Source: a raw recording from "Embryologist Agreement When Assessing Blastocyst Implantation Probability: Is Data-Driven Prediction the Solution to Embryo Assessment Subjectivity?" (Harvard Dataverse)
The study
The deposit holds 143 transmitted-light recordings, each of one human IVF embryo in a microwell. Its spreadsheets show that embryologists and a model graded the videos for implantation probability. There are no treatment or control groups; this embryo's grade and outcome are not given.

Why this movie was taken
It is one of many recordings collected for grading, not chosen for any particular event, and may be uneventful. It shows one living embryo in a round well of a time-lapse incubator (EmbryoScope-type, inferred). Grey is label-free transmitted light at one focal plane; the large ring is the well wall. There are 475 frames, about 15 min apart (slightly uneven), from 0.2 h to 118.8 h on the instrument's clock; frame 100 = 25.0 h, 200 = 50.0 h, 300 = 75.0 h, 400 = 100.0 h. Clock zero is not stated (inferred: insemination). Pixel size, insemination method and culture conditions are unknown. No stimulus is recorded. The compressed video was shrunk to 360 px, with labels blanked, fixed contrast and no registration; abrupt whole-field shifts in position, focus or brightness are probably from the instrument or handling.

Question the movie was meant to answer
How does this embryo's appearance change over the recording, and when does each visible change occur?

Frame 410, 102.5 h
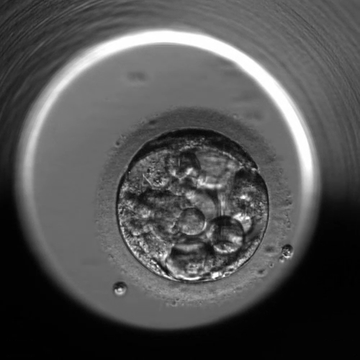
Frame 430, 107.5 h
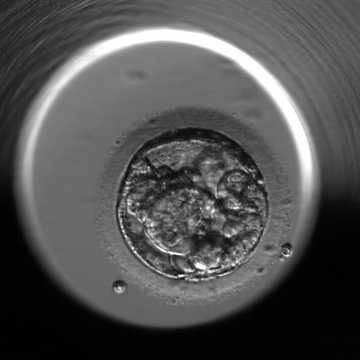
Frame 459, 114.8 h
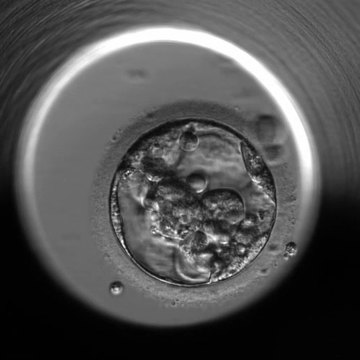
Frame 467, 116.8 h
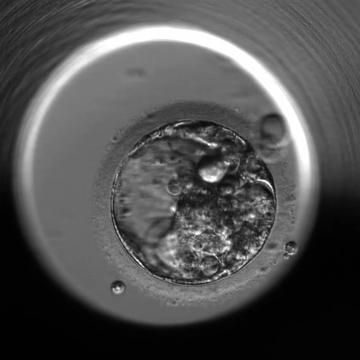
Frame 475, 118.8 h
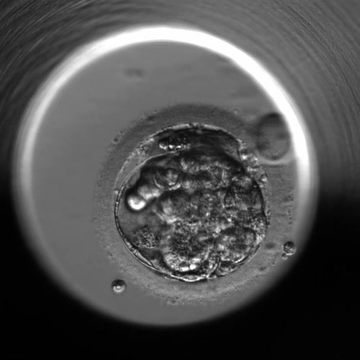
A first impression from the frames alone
A smooth body outside the zona grows during blastocyst expansion and does not deflate during collapse. Seen: a small blurred body appears at about 109.8-110 h, is still small at 111.8 h, has two lobes at 114.8-115.3 h, and is a large, smooth, mostly clear vesicle at 116.8 and 118.8 h. It stays inflated while the embryo loses most of its fluid at 118.0-118.3 h. Established: blastocysts can herniate cells or vesicles through natural or ICSI-made gaps in the zona. Inference: the body behaves like a one-way valve, filled under pressure and sealed by a narrow neck or pinched off. It looks more like fluid or a bleb than a group of cells. If so, herniation began while the zona was still thick, and the zona may have been breached locally rather than by thinning. Drifting debris is less likely because the body grows in place.

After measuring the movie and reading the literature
Blister outside embryo's shell grows in steps
In one human embryo a small blister appeared on the outside of its still-thick shell, grew in three steps around times of swelling, and was still there after each of three shrinkages; the likeliest cause, not seen directly, is part of a cell squeezed through a small gap, which is already known to happen.

The decisive tests are missing: no focal stack, stain or insemination record exists here, and my automated size measure failed its control. What follows is one embryo, one plane.

Around 110 h this blastocyst lies inside a still-thick zona. Between frames 439 and 440 a small out-of-focus body appears on the outer zona at upper right, where nothing was visible before. Drifting specks cross the region but move every frame; this body stays and follows the zona by 2-3 px. Single-plane, unaveraged frames cannot invent a body persisting for 36 frames, although defocus and the bright well wall blur its size.

It enlarges in three steps: 440-441, 454-460 (a second lobe) and 469-472 (lobes merge). Between the first two it holds 15-17 px in height. It is still present after 3 of 3 shrinkages of the embryo; at the third its height reads about 50, 52 and 48 px at 472, 473 and 474.

Evidence against a clean link to expansion: the left wall peaks near all three steps, but the right wall falls through the third (77.2 to 72.2 px, 468-471) and upper-left dips, so the tracks agree for 2 of 3. The left track stays high at 473, after collapse, so it follows the shell. The body's top edge retreats 3-4 px after the second and third shrinkages, and contaminated area falls about 20%. Growth-radius correlation was only 0.33. Slight deflation is not excluded.

The best explanation, inferred at about 75%, is early herniation of part of a trophectoderm cell through a small gap outside the focal plane. Such a cell part need not drain with the blastocoel, so a valve is possible but unnecessary. No gap or neck is seen.

Of three other movies, all show material outside the zona. Two push cells through slits that appear abruptly on day 3, which I infer to be assisted hatching. One, UHIK_628, has a similar lasting vesicle without a visible slit, but loses at least two other bodies at 460-463. Retention is not a rule, and no body-free movie served as a control.

The deposit record does not mention this; the source paper was not readable. The nearest paper opened, PMC8933899, reports herniation of one or a few trophectoderm cells and cites a small slit in ICSI blastocysts. Only the stepwise timing with persistence was not found in print, and the most relevant paper, Inoue 2019, could not be opened.

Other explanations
1. Fluid sac continuous with the blastocoel and valved by a narrow neck: about 10%. For: clear upper lobe, steps near expansion. Against: still present after 3 of 3 shrinkages, which needs a tight valve; no neck seen. Slight deflation, not excluded, would favour it.
2. Pinched-off vesicle or fragment pushed through the gap: about 8%. For: retention; the second lobe could be a second extrusion. Against: lobes enlarge again at 454-460 and 469-472.
3. Swelling of a pre-existing zona-attached cumulus cell or remnant, unrelated to the embryo's cycle: about 4%. For: debris at lower right does bleb at 242-254, and I have no test of dependence on expansion. Against: nothing visible at this site before 440.
4. Drifting debris landing: about 2%. Specks cross this sector but move frame to frame; this is fixed and gains lobes.
5. Focus change revealing a fixed object: about 1%; nearby zona texture keeps its sharpness across 439-440.

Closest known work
Nearest opened: PMC8933899 (passages), human EmbryoScope blastocysts: first hatching seen as herniation of one or a few trophectoderm cells; it cites Inoue et al. 2019 for a small zona slit in some ICSI blastocysts with trophectoderm herniation. Same: small local breach, early herniation. Differs: cells rather than a smooth vesicle; no stepwise growth or behaviour during collapse in the passages read. Inoue 2019 was searched for and not found, not opened; it may already show this picture.
PMC5760060 (opened, passages): after a hole is made the zona does not thin and cells herniate as the blastocoel expands. Differs: man-made hole.
PMC5383253 (opened, passages): mouse 8-shaped hatching in which the outside part collapses. Differs: the outside part is a blastocyst portion and deflates.
PMC6334947 (opened, passages): human blastocyst contraction counts; no extra-zonal vesicle in the passages read.
PMC8892202 (opened, passages): pre-drilled holes let cells herniate for biopsy; man-made.
PMC4682972, PMC7169924: seen in search results only.
Left as new: only the stepwise timing with persistence through shrinkages, in one embryo.

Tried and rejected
Difference area of the body: rejected because a body-free zona sector gave the same curve; its falls after collapses are reported all the same. Zona-radius measures in checks: too noisy. Growth-radius correlation 0.33: weak and from poor inputs, so it does not support dependence on expansion. Edge tracking at x=247-252: sampled the wrong columns. Top-edge track is invalid at 440-442 and 454-460, where it jumps to y=100-127. Slit or handling step in this movie at 278-300 and 385-390: none seen in this plane. Body pushing the embryo off the well wall (well shift about 2.8 px by 472): not separable from stage drift. Image processing as the source: one native focal plane, every frame kept, no averaging or projection here; shrinking to 360 px and compression cannot make a fixed body persist and grow over 36 frames, but defocus and nearness to the bright well wall do blur its outline and can distort size, especially after 460.

